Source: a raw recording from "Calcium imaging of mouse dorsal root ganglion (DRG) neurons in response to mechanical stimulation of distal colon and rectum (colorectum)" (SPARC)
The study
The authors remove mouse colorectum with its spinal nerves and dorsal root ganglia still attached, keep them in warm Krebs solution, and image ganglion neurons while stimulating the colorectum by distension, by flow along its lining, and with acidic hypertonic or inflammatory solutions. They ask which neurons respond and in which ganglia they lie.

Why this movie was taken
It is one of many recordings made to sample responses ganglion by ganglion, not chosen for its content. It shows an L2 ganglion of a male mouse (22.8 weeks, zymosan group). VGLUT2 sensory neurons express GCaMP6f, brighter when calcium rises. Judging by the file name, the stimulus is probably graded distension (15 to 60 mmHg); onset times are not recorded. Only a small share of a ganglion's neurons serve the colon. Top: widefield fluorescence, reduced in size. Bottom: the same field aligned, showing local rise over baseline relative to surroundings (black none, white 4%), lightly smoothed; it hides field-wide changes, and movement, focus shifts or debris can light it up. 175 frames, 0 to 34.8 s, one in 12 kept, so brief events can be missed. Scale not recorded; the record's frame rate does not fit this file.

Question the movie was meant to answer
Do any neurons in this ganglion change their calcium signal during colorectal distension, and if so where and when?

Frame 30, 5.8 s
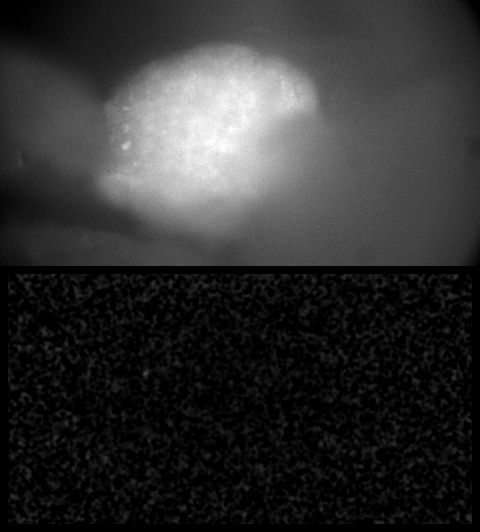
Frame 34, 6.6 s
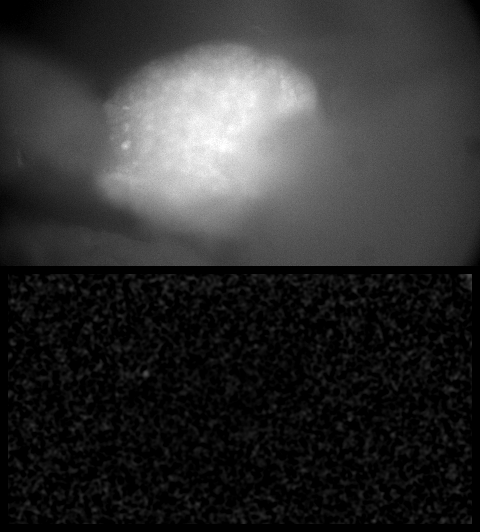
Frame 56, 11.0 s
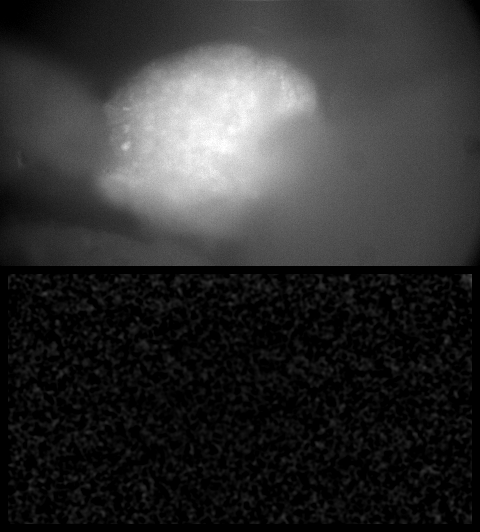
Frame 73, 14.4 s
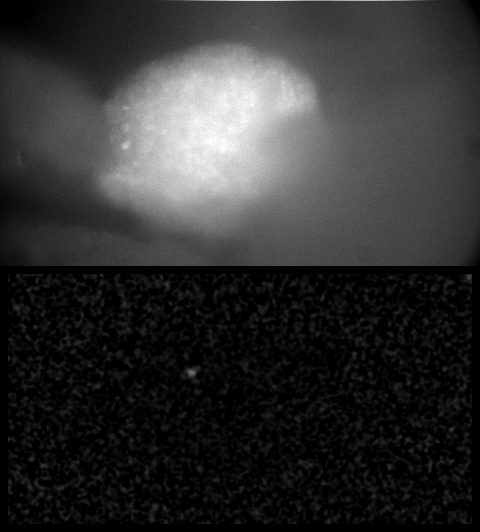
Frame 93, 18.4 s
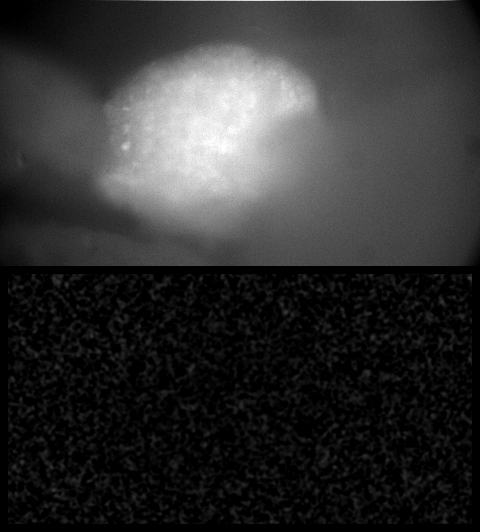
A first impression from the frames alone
Four held pulls on the ganglion, each at least as large as the last measured ones, act as a built-in stimulus and force record. From the notes' measurements, the ganglion is pulled and held at about 5.8-10.4, 12.3-17.0, 18.7-23.5 and 25.1-30.1 s. The third pull is larger than the first two and the fourth is the largest. The holds last close to the 5 s steps used in this preparation and the pattern repeats in a second distension run. Inference: colonic pressure reaches the ganglion as tension along its nerve. This supplies the missing onset times, and the displacement might also grade with pressure. It also raises the possibility that traction on axons or ganglion, and not gut-wall stretch, excites some neurons in such preparations.

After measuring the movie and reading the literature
Ganglion nudges time gut stretches, not their force
During recordings in which the attached gut is probably inflated, the whole tissue block around the nerve ganglion shifts in steps of about five seconds; the steps probably date the inflations, but their size does not reliably follow pressure, and whether the shift itself makes neurons fire could not be tested.

The decisive tests, a pressure or valve record and a disconnected colon or slack nerve, cannot be run on these files. What follows dates movements; their cause is inferred.

The first reader proposed that four held pulls on this L2 ganglion record stimulus time and force, and that traction might itself excite neurons. The timing part probably holds, the force part fails, and the traction part is untested, with no evidence favouring it.

Seen. Registration checked on synthetic shifts finds 4 of 4 upward holds at 6.0-10.6, 12.4-17.2, 18.8-23.6 and 25.2-30.2 s, 10-30 times resting jitter. Dust on the optics stays still while the same measure detects an imposed shift, so tissue moved, not the camera frame. Neighbouring tissue moves too, and in-plane strain is about 0.1% or less: the ganglion is carried, not visibly stretched. Keeping one frame in 12 and shrinking the image could not produce repeated square holds, though edge-row fills make amplitudes less secure than times.

Repetition. All four other distension movies show steps of about 5 s: four clear in 2d, within 0.2 s of these times; three clear of four in 4d; four in an L1 ganglion; three plus a weak fourth onset in T13, once frame offsets are removed. The single shear movie shows one decaying shift instead. The published protocol is four 5-s pressure steps, so the holds very probably mark them.

Force. Peaks of 0.85, 0.64, 1.00, 1.80 px here and 0.86, 0.21, 1.09, 2.15 px in 2d contradict a non-decreasing series, which holds in one of four scoreable runs. Shear flow shifts the ganglion 3.5 px, more than any step in these two runs. In fairness, the fourth hold is largest in all three runs of this ganglion.

Traction. Five cells were followed. Peaks fall in holds in 9 of 14 cases here and 15 of 25 in 2d, against 55% and 53% of the time; no cell's peak count exceeds chance. The largest transients of three cells here lie outside holds. Against this, cell B has small peaks in all four holds and responds strongly in hold 4 of 2d, and its activity overlaps the shear shift (p=0.01 or 0.06). Yet B is silent in hold 3 of 2d, a larger pull than hold 1, and fires in shear with almost no displacement. It may be an ordinary distension-responsive or spontaneously active neuron; five selected cells cannot settle this.

Source. The authors report translation above 30 um during distension or shear and caption a plot of it, treating it as artefact. What remains is practical: the alignment trace can probably restore step times to 0.2 s plus an unknown delay. That is housekeeping, not new biology.

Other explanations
1) Camera or frame-offset artefact: under 0.02 for the main movie (static dust with positive control). Such offsets do occur in T13.
2) Movement of the chamber or tissue bed by valves, fluid lines or bath level, not tension along the nerve: not excluded, about 0.4. For: neighbouring tissue moves nearly as much; strain no more than 0.1%.
3) Tension along the nerve from the colon: about 0.5, untested.
4) Stage drift or spontaneous colonic contraction: about 0.05; square shape and 0.2-s repeatability argue against.
5) Traction excites neurons: about 0.05, untested directly. Five cells were followed (A-E). Transient peaks fall in holds in 9 of 14 cases in the main movie (holds fill 55% of the time) and 15 of 25 in 2d (53%); no cell's peak count exceeds chance (lowest circular-shift p=0.15). The largest main-movie transients of A (3.8 s), B (33.8 s) and C (32.4 s) lie outside holds, D (14.6 s) inside.
Against this negative reading: B has small peaks (1.0-2.2%) in all 4 holds of the main movie, 5 peaks before its large ones after the last release, and its largest (8%) is in hold 4 of 2d; A has 4 of 5 peaks in holds of 2d (p=0.15); B in shear gives p=0.06 by peaks and p=0.01 by clipped activity. B may therefore be a distension-responsive cell. But B has no peak in hold 3 of 2d, where displacement (1.09 px) exceeds hold 1 (0.86 px, two peaks), and peaks at 5.5% at 28 s in shear with displacement near zero. Wall stretch or spontaneous firing explains it as well. A, C and E have no peaks during the 3.5-px shear shift, but C and E are also silent in one distension run, so only A is informative, and focus may differ.

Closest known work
Nearest: PMC7991386 (opened, read in part): same laboratory, preparation and stimuli; reports and plots translation during distension. Left as new: only the use of the shift to recover missing step times, and that its size is not reliably graded in these runs. PMC6513768 (opened, read in part): earlier version in L5-S1 ganglia with the same 5-s steps; says imaging needs translation of no more than a few microns and that computer-controlled valves replaced manual handling for that reason. It does not use movement as a signal in the passages read. PMC9843873 (not opened; abstract seen): axonal membrane stretch suppresses excitability at nodes; different preparation and opposite in sign to traction-evoked firing. Searches on nerve stretch, mesenteric afferents and motion as a stimulus record showed no closer match in titles and abstracts.

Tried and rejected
The first registration had a sign error and diverged; discarded and redone with a synthetic test. Gradient registration was unreliable on T13 and L1; replaced by exhaustive correlation. T13's one-pixel jumps coincide with a black row 0 and vanish when one row is subtracted in those frames; the opposite sign of correction makes them worse. Many apparent 'cells' in 4d rise with displacement and look like dust crescents; the 2.2% spot at (191,125) in 3s also follows displacement. Neither was counted as neural. Conversion to micrometres was rejected because the scale is not recorded. Cell C in 2d and 3s gives small p-values (0.00-0.03) with no peak and a signal under 0.4%; treated as noise or residual motion, but reported. Cells were chosen because they had large transients, and several tests were run without correction.

